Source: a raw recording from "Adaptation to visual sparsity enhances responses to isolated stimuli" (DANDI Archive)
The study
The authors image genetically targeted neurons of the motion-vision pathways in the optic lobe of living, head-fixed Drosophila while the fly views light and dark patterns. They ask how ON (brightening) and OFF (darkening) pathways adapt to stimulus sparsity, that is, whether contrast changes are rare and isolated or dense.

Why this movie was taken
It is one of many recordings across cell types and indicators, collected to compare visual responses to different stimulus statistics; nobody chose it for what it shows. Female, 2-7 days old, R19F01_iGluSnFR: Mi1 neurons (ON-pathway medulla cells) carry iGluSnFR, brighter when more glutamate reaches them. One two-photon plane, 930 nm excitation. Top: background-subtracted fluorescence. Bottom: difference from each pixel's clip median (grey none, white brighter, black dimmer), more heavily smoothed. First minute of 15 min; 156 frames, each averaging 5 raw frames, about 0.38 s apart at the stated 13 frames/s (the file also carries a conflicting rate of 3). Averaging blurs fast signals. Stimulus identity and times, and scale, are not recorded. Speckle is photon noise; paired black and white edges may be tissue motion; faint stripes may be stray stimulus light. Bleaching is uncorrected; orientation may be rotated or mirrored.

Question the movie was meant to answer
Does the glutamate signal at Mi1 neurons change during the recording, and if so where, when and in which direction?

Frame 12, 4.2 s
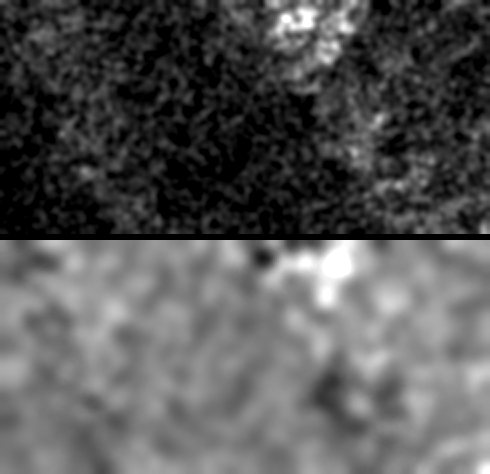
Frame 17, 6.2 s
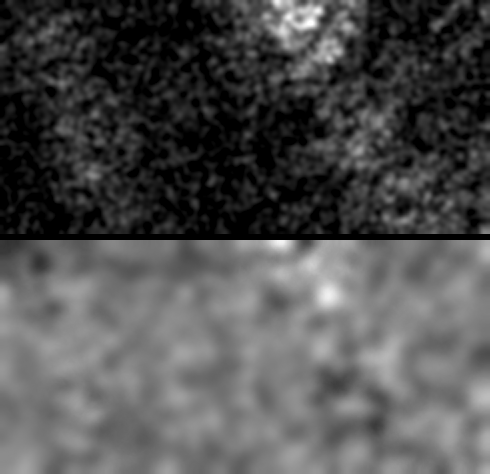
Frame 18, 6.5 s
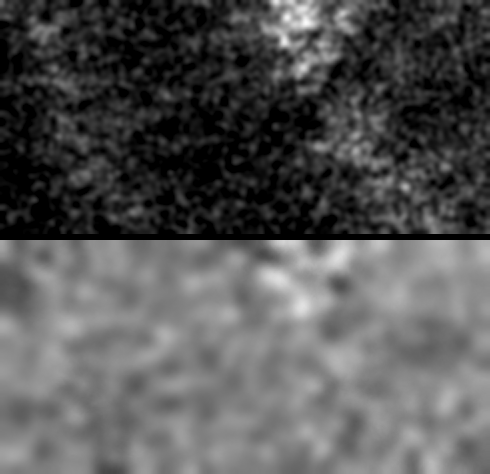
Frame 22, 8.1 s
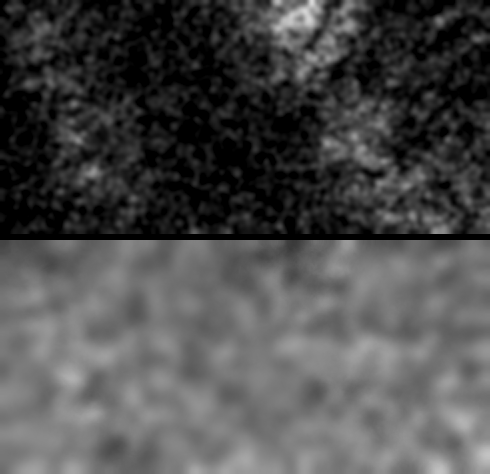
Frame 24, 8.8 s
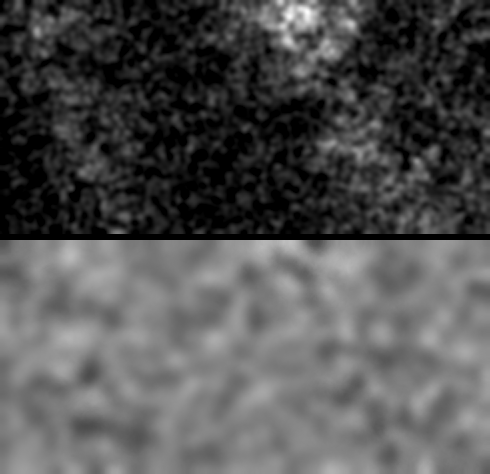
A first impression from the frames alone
Glutamate signal falls in each probable light period and rebounds when it ends. Field-wide photon grain coarsens seven times about 2 s apart. Both bands tend to dim with it and recover in fine grain, most clearly at 7.3, 9.2 and 15.4 s, while the nearly dark gap hardly changes. From other work, L1 releases glutamate in darkness and less in light, so the sign fits L1 input to Mi1 dendrites. Light timing is inferred from grain, and the movie does not identify the releasing cell. The first cycle is masked by displacement in the bright band.

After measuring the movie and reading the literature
Glutamate at fly ON-neurons drops during light flashes
In each of seven probable light flashes the glutamate signal in one band of fly Mi1 neurons falls, and it recovers afterwards (34 of 35 flash cycles over five flies), which matches a published response of these cells to light.

Mi1 neurons are excited by brightening, yet L1, which drives them, is most active in darkness and releases glutamate that inhibits Mi1. A glutamate sensor on Mi1 should dim in light. The first reader saw this in a noisy movie, using coarser photon grain as a stand-in for light.

The decisive controls could not be run: there is no stimulus log, inert fluorophore, ON-responding cell or L1 silencing. What remains is timing, place and repetition.

Grain rises in seven blocks about 2.04 s apart, from 3.9 to 17.2 s. In the main movie the faint left band dims in seven of seven blocks, by 11.5% on average, and the right band in six of seven, by 6.5%; the dark gap does not fall (15). Later frames never produce as much (23). The left band rises at every offset (22). Some details need correcting. The 9.2 s jump is inflated by stray light across the upper scan rows (23). The clump is weaker only as a percentage. Overshoot beyond the dark level is seen in five of six left intervals, by a measure biased upward (26).

Across five Mi1 flies the left band dims in 34 of 35 blocks, or 35 of 35 once each row is corrected by its own dark pixels (15, 26). The right band is inconsistent and does not dim in fly 889. One L3 movie, a dark-preferring cell, falls in seven of seven blocks, which agrees with grain meaning light (12).

Could detector or processing cause it? Equally bright pixels fall more on the left than on the right in five of five movies, though only modestly in the main one (22). Stray-light correction, in-plane motion regression and clipping checks leave it in place (15, 23, 26). Averaging five frames cannot create a two-second cycle, but it blurs the edges. The harshest test, removing six image modes learned from later frames, shrank the effect everywhere. It kept seven of seven left cycles in four movies but abolished the effect in 889 (26). Those modes may contain true visual responses as well as movement, so this weakens confidence slightly without deciding the matter. Focus change was not measured directly.

The source paper was not found (10, 14, 20), and only its abstract was read (8). The result is published: PMC6845231 put iGluSnFR in Mi1 and found a fall at light ON and a rise at light OFF in layers M1 and M5, with weak signals rising to both in M9/10 (16, 19). The stronger and weaker bands here may reflect that difference, but layers cannot be named from the movie, and L1 as source is inferred.

The dimming is seen; its cause is not directly tested. It is the expected response to what is probably an opening flash sequence, and nothing firm is new.

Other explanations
(1) Detector gain loss under stray light: about 2% as main cause. Predicts dimming proportional to brightness. Against: matched-brightness difference in 5 of 5 movies (22); in the main movie percentage change is not uniform (-6.6, -9.6, -7.6, -3.5% up the brightness bins) (12). In the main movie the band contrast is modest, so a small contribution is not excluded.
(2) Background subtraction under stray light: below 2% as main cause. Would shift gap and bands alike; the gap changes +0.3 (15). It does distort frames 25 and 40; row correction keeps 35/35 left cycles (23, 26).
(3) Light-locked motion or focus shift: about 2%. In-plane regression changes nothing (15). Focus cannot be measured directly; mode removal leaves 7/7 left cycles in four of five movies, not 889 (26).
(4) Glutamate from cells other than L1: about 15-20%. Untestable here; published M9/10 signals rise to both ON and OFF (19).

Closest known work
PMC6845231 (eLife 2019): opened, targeted passages (16, 19). Same: iGluSnFR in Mi1 with an R19F01-based driver, in vivo two-photon, full-field flashes; signal falls at light ON and rises at light OFF in M1 and M5, same polarity as L1 calcium, opposite to Mi1 calcium; weak M9/10 signals rise to both. Differs: 5 s flashes against about 1 s here, identified layers, pharmacology. Nothing firm is left as new. Seen only as search abstracts: PMC6079023 (L1 stimulation hyperpolarises Mi1) and PMC3088675 (candidate glutamatergic optic-lobe cells) (11), PMC11450186 (luminance gain control) (17).

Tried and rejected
Whole-minute correlation of grain with brightness gave weak, mixed signs because drift and later stimuli swamp it (9); replaced by per-cycle contrasts. My earlier claim that every Mi1 movie overshoots at offset is withdrawn: the raw left-band count is 24 of 30 intervals (25 of 30 row-corrected) by an upward-biased measure, and only 3 of 6 raw in 681 (26). Row correction, in-plane motion regression and late-frame nulls did not remove the left-band effect (15, 23, 26). Six-mode removal shrank it in all five movies and abolished it in 889 (26). Cross-fly left-band correlations are 0.35-0.88 in the flash period, 0.04-0.40 after 19 s (15); later slow changes were not pursued because stimuli are unknown.
Processing: clipping of the displayed difference is at most 0.54% of band pixels in the flash period (26). Five-frame averaging (0.38 s) is short against the 2.04 s cycle and cannot create it, but blurs edges, so latency and overshoot size are unreliable. Median subtraction sets only the zero; per-frame background subtraction is dealt with by row correction.

